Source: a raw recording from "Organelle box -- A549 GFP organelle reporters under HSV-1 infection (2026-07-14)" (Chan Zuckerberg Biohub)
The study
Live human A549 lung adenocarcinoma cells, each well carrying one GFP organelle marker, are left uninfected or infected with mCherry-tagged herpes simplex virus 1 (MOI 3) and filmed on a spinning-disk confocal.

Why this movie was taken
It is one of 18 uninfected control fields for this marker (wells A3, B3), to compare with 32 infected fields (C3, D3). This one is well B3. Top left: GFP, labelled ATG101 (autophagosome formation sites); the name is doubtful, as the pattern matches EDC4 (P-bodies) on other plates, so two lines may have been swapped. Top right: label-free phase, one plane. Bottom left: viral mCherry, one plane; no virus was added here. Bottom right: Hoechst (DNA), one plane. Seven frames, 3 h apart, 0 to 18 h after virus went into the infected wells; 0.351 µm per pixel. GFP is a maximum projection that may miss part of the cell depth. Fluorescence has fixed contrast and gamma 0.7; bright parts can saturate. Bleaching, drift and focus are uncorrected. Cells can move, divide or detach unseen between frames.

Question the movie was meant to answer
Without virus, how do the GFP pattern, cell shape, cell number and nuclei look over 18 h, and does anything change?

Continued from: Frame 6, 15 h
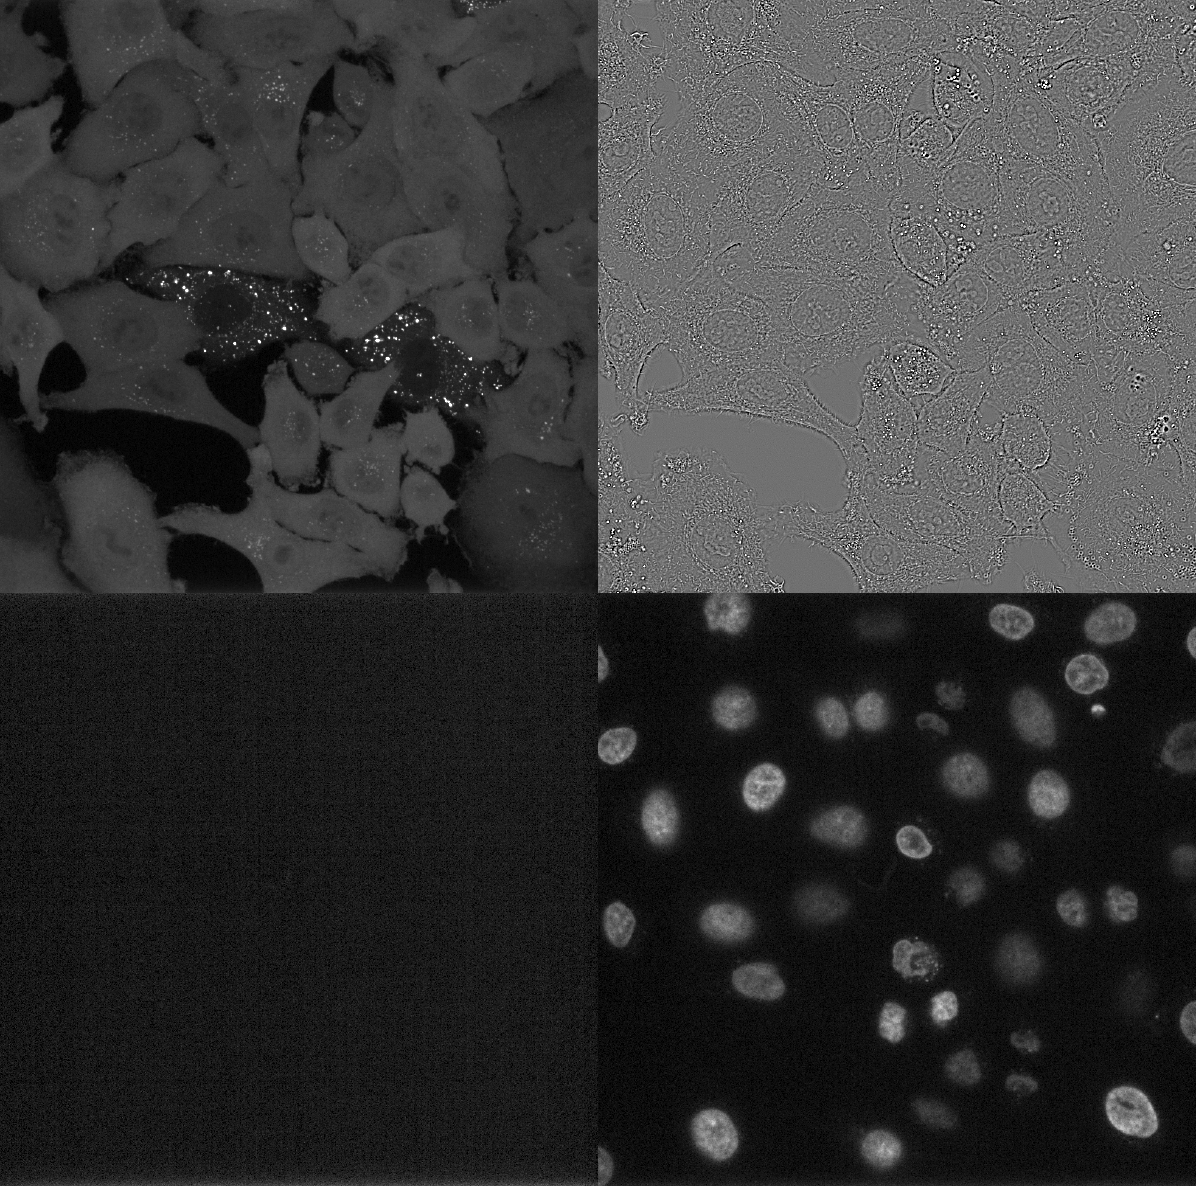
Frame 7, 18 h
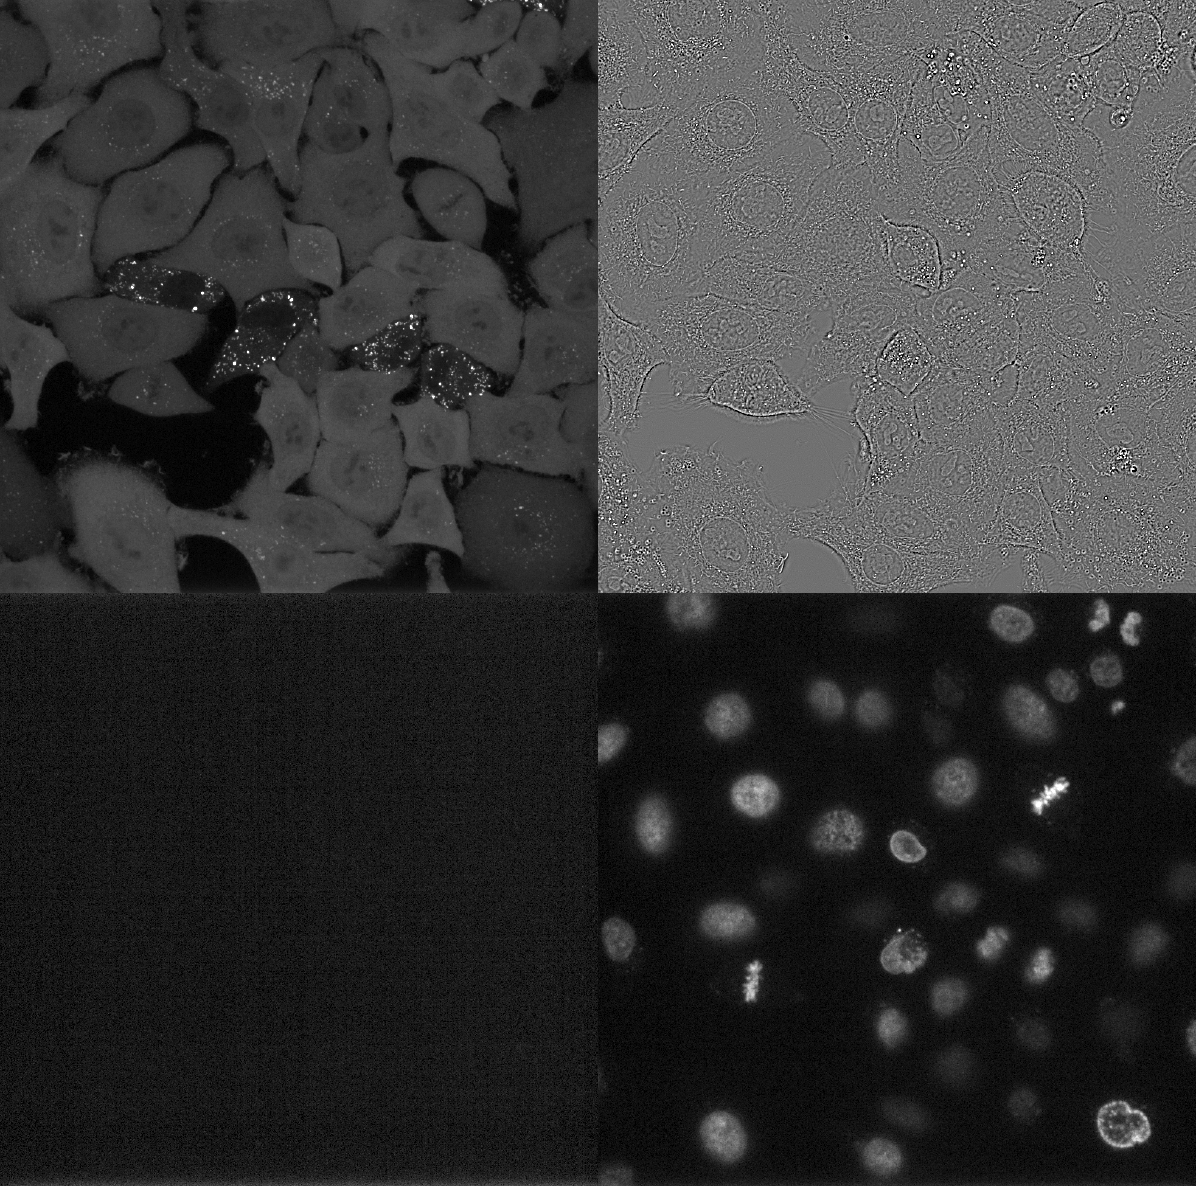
The division wave continues, and now includes both strongly punctate cells. Each is replaced by two smaller cells with puncta and dark nuclei. The second pair's compact, bright nuclei suggest they have only just left mitosis. Puncta were therefore either carried through division or rebuilt quickly. In U2OS cells P-bodies, including those marked by EDC4/Hedls, disperse at mitosis and re-form during cytokinesis, and daughters keep no memory of the mother's P-body number (PMC3534667). All four daughters here are strongly punctate, which favours a stable, cell-specific state over transient stress.

Two upper-right nuclei have also become pairs, and two ordinary cells are caught in metaphase with chromosomes aligned in plates. Both metaphase cells still contain puncta, one of them several bright ones beside the plate, so the dots have not fully dispersed. That sits awkwardly with simple P-bodies, but two cells cannot identify the marker. One or two other nuclei have clumped or granular chromatin, perhaps prophase or only a sharper focal slice. The metaphase cell by the lower-left gap has drawn in and left thin retraction fibres, so the gap there has widened. Four more completed divisions plus two metaphases strengthen the case for partial synchrony. The daughters seen at 15 h are respreading, with rounder nuclei.

The vacuolated cell keeps a coherent, lobed nucleus beside its specks. mCherry remains blank, so uninfected cells stay attached and proliferating at 18 h.

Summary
These uninfected A549 cells spread, migrate into free space, and then divide. At 0 h a patchy layer of just over 30 nuclei covers a little under 60% of the field. From 3 to 12 h cells flatten, crawl and make contacts, reaching about 80% cover, and several indented nuclei become rounder, probably as spreading changes the forces on them. A first probable division shows at 12 h. Division then takes over: six pairs of daughters appear by 15 h, and four more pairs plus two metaphase plates by 18 h, leaving roughly 45 nuclei and nearly 90% cover. The daughters seen at 15 h are respreading by 18 h, while a mitotic cell draws in its edges and reopens part of the lower-left gap.

Most cells keep the marker diffuse, and their puncta fall by about half between 0 and 6 h and stay below the starting level. Two neighbours keep many large puncta and dark nuclei from 0 to 15 h; both divide by 18 h, and all four daughters have the same pattern. Viral mCherry shows no cell-associated signal. A vacuolated cell with Hoechst-positive specks remains attached throughout and keeps a coherent nucleus late on.

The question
The movie answers this clearly for one field, except for what the marker is. Without virus, cells remain attached and spread (0 to 12 h), nuclei stay largely smooth and intact, and cell number rises, mainly through division (15 and 18 h). Temporary rounding, small paired nuclei and condensed chromosomes therefore need not mean infection. The diffuse GFP level hardly changes, but puncta in ordinary cells decline early. Two of three other uninfected fields show an even larger drop by 3 h; the third starts with few puncta. Early loss of puncta in infected wells therefore cannot be credited to virus alone; fading plating or handling stress is a likely cause, and a shift in projected depth is not excluded. Strongly punctate cells exist at 0 h without virus. Neither ATG101 nor EDC4 identity can be settled here. Three-hour sampling, single-plane Hoechst and cells crossing the border limit exact counts.

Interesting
1. The two strongly punctate cells are adjacent, share one pattern, divide within the same 3 h and pass it on. In U2OS cells P-body number is not remembered through division (PMC3534667), so a lasting difference in the cells is more likely than chance. They may be sisters from a variant clone, or a different tagged line mixed in. Bright puncta at the upper-right border from 0 h mark another such cell, and similar cells occur in both fields checked from the other uninfected well, so the subpopulation recurs. Heritability over one division is fairly sure; the cause is a guess. Sorting clones, sequencing the tag junction and staining for EDC4 and ATG101 would test this.

2. Divisions cluster after 12 h. Plating or imaging conditions may have partly synchronised the cells. Three other uninfected fields also gain daughter pairs mainly late, though two of them already have mitotic cells at 0 h, so synchrony is partial; confidence is moderate. Counting mitoses in all 18 controls at shorter intervals, with a FUCCI cell-cycle reporter, would test it.

3. A small Hoechst-positive body stays near one upper-right nucleus from 0 h and is still beside the daughters at 18 h. It could be a micronucleus that was not reincorporated, or engulfed DNA. Persistence is likely, identity uncertain. Lamin B1, cGAS and LAMP1 staining with z-stacks would distinguish them.

